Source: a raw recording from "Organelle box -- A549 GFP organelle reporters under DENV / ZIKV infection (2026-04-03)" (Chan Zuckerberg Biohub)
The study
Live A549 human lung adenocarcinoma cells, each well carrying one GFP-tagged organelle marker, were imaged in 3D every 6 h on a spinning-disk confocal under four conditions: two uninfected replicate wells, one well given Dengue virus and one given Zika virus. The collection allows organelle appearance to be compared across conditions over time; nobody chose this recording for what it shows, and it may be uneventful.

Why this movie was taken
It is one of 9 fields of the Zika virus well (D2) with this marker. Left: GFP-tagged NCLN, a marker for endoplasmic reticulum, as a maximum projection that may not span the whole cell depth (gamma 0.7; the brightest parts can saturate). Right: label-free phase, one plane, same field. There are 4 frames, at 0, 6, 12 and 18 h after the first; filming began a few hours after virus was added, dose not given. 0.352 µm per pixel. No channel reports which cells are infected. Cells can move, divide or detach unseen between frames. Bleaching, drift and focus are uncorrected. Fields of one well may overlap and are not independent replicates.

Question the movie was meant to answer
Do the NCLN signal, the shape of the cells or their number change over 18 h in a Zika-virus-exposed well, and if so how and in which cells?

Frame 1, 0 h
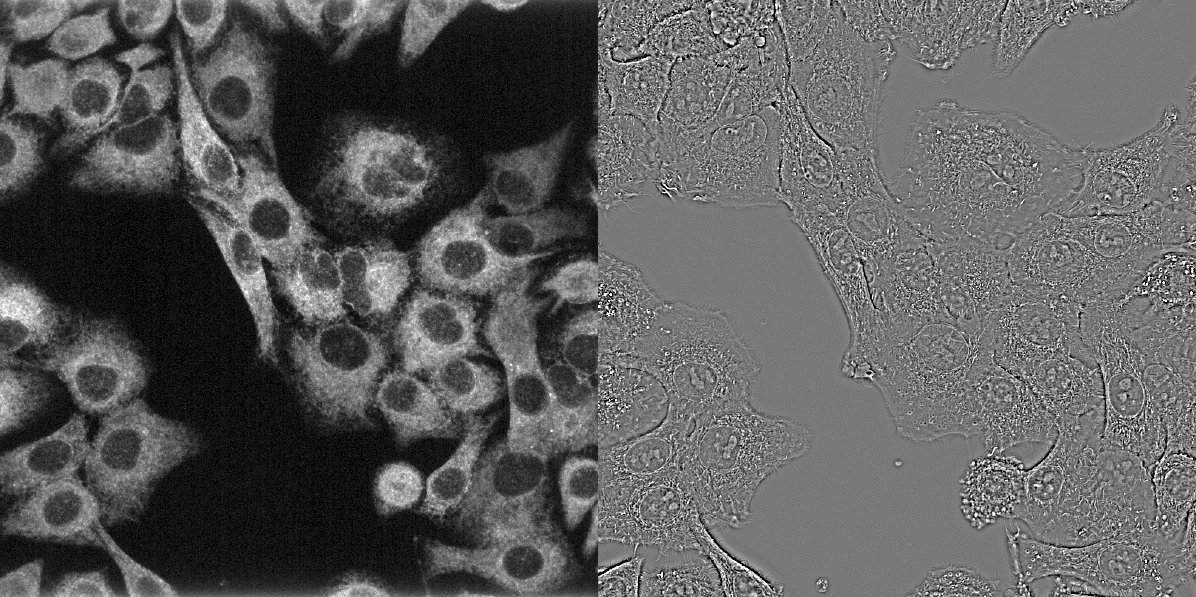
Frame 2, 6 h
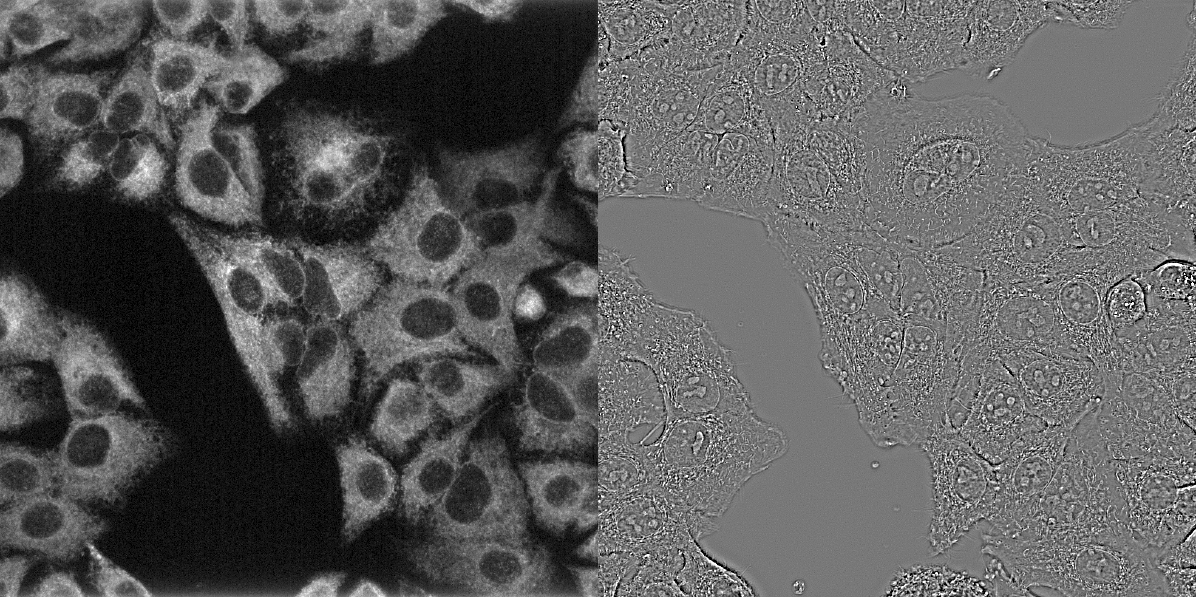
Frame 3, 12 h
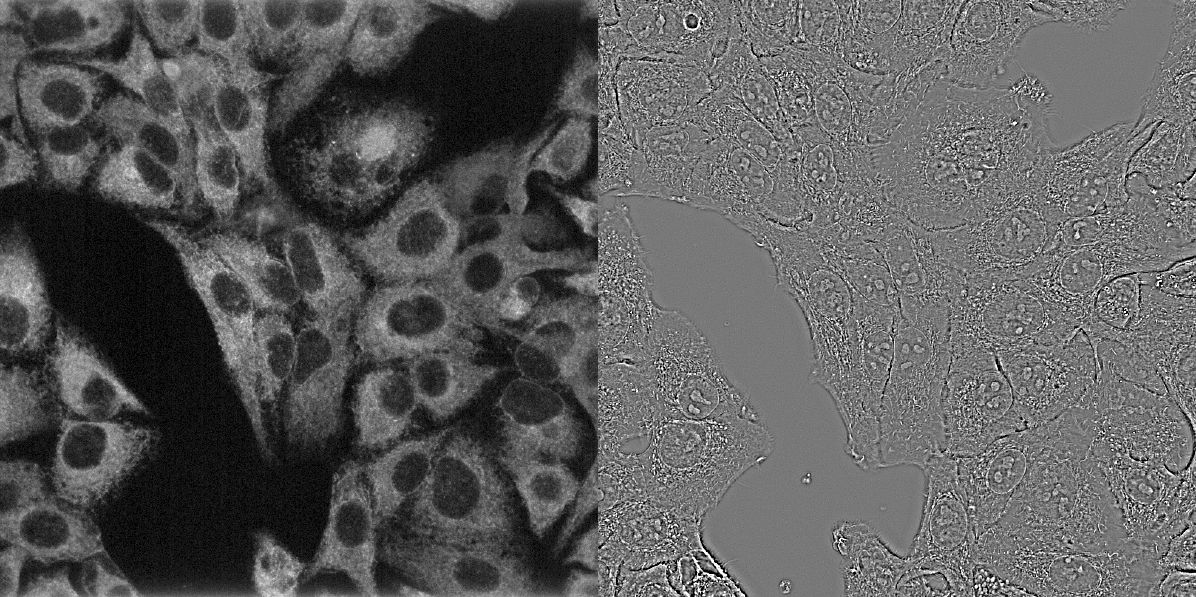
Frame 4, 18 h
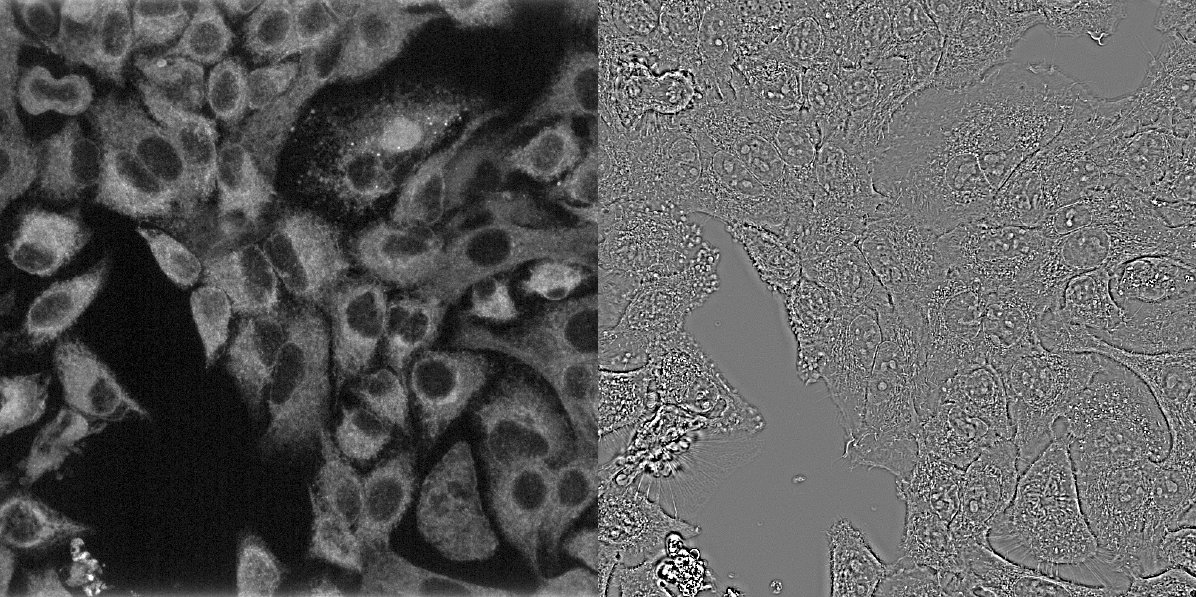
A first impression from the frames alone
Diffuse juxtanuclear ER condenses into a compact NCLN mass that persists while the cell stays spread. Seen: NCLN is diffuse around the nuclei at 0 h, a loose patch at 6 h, a smooth-edged mass about 13 µm across at 12 h, and still a mass at 18 h. The peripheral network is sparse and coarse. Known: Zika copies its RNA in remodelled ER near the nucleus, and large perinuclear ER compartments are described in infected HeLa cells [PMC10754076]. Inference: the gradual build-up in a spread, attached cell suits a regulated reorganisation better than collapse during death. It could be a viral compartment, stacked stress ER, or a centrosome-centred ER cluster typical of a polyploid cell. Compact masses occur in other Zika fields and not in the three uninfected fields compared, but all Zika fields come from one well.

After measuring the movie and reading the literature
Cell's membrane network rounds into one compact mass
In a well given Zika virus, one very broad cell with two nuclear profiles rearranged an irregular bright area of its endoplasmic reticulum into a smooth, even, 13-micrometre mass beside the nuclei over 12 hours while staying spread, which resembles the already described flavivirus compartment but cannot be shown to be viral here.

Infection of this cell cannot be tested here: there is no viral marker and no z-stack. Counting also does not tie the feature to Zika. At 18 h a size-matched detector finds 1 juxtanuclear patch in each of the two Zika movies, 9 in the Dengue movie and 1 in each of the three uninfected movies.

What is seen is clear, in one cell. A very broad A549 cell with two nuclear profiles starts with bright, irregular ER around its nuclei. By 12 h the brightest ER is a smooth, even mass about 13 µm across beside the nuclei, still present at 18 h, while the cell stays spread. Area above twice typical level goes from 200 to 143 µm², solidity from 0.78 to 0.95, without saturation. 'Gradual build-up' is not supported: the region's share of projected signal was 0.29, 0.33, 0.24, 0.24, and scaling the hand outlines does not give a rise by 12-18 h. A maximum projection could alter share and smooth texture, but display or saturation cannot produce the rounding.

Is it special? Within a fixed 5 µm disc its variation (0.047, 0.059) is below all 12 control detections (0.089-0.189). However, the 3 ZIKV_7 detections (0.101-0.145) and 15 of 17 Dengue detections lie within or above the control range's lower limit, so evenness distinguishes this cell, not virus wells. By eye, unblinded, ZIKV_7 and Dengue contain compact masses and controls contain softer ones, some beside several nuclei. A broad binucleate control cell keeps diffuse ER for 18 h.

I favour a flavivirus-type juxtanuclear ER compartment at about 60%, mainly because form, size and timing agree with published work; cause and mechanism are inferred. A centrosome-centred ER cluster in a multinucleate cell is the main rival (about 26%).

The source has no paper. The nearest paper opened, PMC8699624, already describes Zika condensing ER into one compact juxtanuclear viroplasm between 12 and 24 h. PMC13288479 reports one-sided replication clusters in about 80% of Zika-infected A549 cells by 24 h, and PMC10754076 films perinuclear compartments of 50-300 µm² in HeLa, where ER share rises to 50.9%. Only the NCLN label and the lack of a measured rise in one cell remain, too little to claim novelty. Staining for dsRNA, a viral protein and centrosomes, the z-stack, and blind scoring of matched multinucleate cells would decide. Interest is low.

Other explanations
1. Centrosome-centred ER of a polyploid or multinucleate cell, about 26%. For: all 3 uninfected movies have juxtanuclear bright patches, e.g. uninfected1_5 at (569,471), 18 h, 146 µm², 3.1x median, beside several nuclei or lobes. Against: in the fixed disc all 12 control detections are less even than this mass; several are centre-peaked, though centre/rim (1.09-1.36) is close to the main cell's (1.04-1.05) in some. The broad binucleate cell in uninfected1_6 keeps diffuse ER for 18 h (one cell). Needed and not run: blind scoring of matched multinucleate cells and a centrosome marker. 
2. Non-viral stress ER or reporter aggregate, about 9%. For: tagged reporter, level unknown. Against: no equally even mass in 3 controls. Not separable from the viral account without staining. 
3. Overlapping cell or engulfed material, about 3%. Against: stays beside the same nuclei at 12 and 18 h, no outline in phase. Needs the z-stack. 
4. Collapse during death, about 1%. Against: spread and attached at 18 h. 
5. Saturation or display, about 1%.

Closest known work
Nearest: PMC8699624 (opened, passages read): Zika in SNB19 cells condenses dispersed ER into one compact juxtanuclear viroplasm between 12 and 24 h, with dsRNA and viral proteins, toroidal or spherical, nucleus indented; DENV2 similar but slower. Same: kind of change, place, timing. Differs: astrocytoma cells, populations stained at set times; the live imaging found in the passages read is of microtubules. 
PMC13288479 (opened, passages read): Zika and West Nile in A549; about 80% of Zika-infected cells have one-sided clusters by 24 h; ER and viral components gather near the centrosome. Same: cell line, virus, place. Differs: fixed cells; the calnexin figure caption is for West Nile; NCLN not in passages read. 
PMC10754076 (opened, passages read): live HeLa ER reporter; small clusters merge into 50-300 µm² compartments at about 16-28 h; DENV too. Differs: ER share rises to 50.9%. 
PMC7708840 (opened, passages read): crescent of dense tubular ER with dsRNA in U87. 
PMC9640912 (opened, passages read): live rise of perinuclear ER signal in DENV infection. 
PMC7505659 (abstract only): nicalin in an ER translocon; no virus. 
Left as new: only that NCLN is in the mass and that one binucleate-looking cell was followed live without a measured rise in share.

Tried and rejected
Disc-minus-ring brightness and a ratio detector did not separate infected from control wells; the second missed the main mass. The contour detector found patches in all control movies. Edge steepness did not discriminate: 0.19-0.23 per µm in the main cell, 0.18-0.25 in controls. Contour-based evenness was dropped: it depends on patch size, and control patches reach 0.058. My first draft quoted a narrower control range from it (0.108-0.169); controls of 110 µm² or more span about 0.097-0.237. The size-matched fixed disc replaced it but was designed after viewing, and its detections are not all independent cells (some recur across frames); it ignores patches under 78 µm² and near the frame border, so it misses some ZIKV_7 masses. ZIKV_5, ZIKV_6, uninfected2_8 and DENV_4 were not opened (five-movie limit). No blind scoring was done.

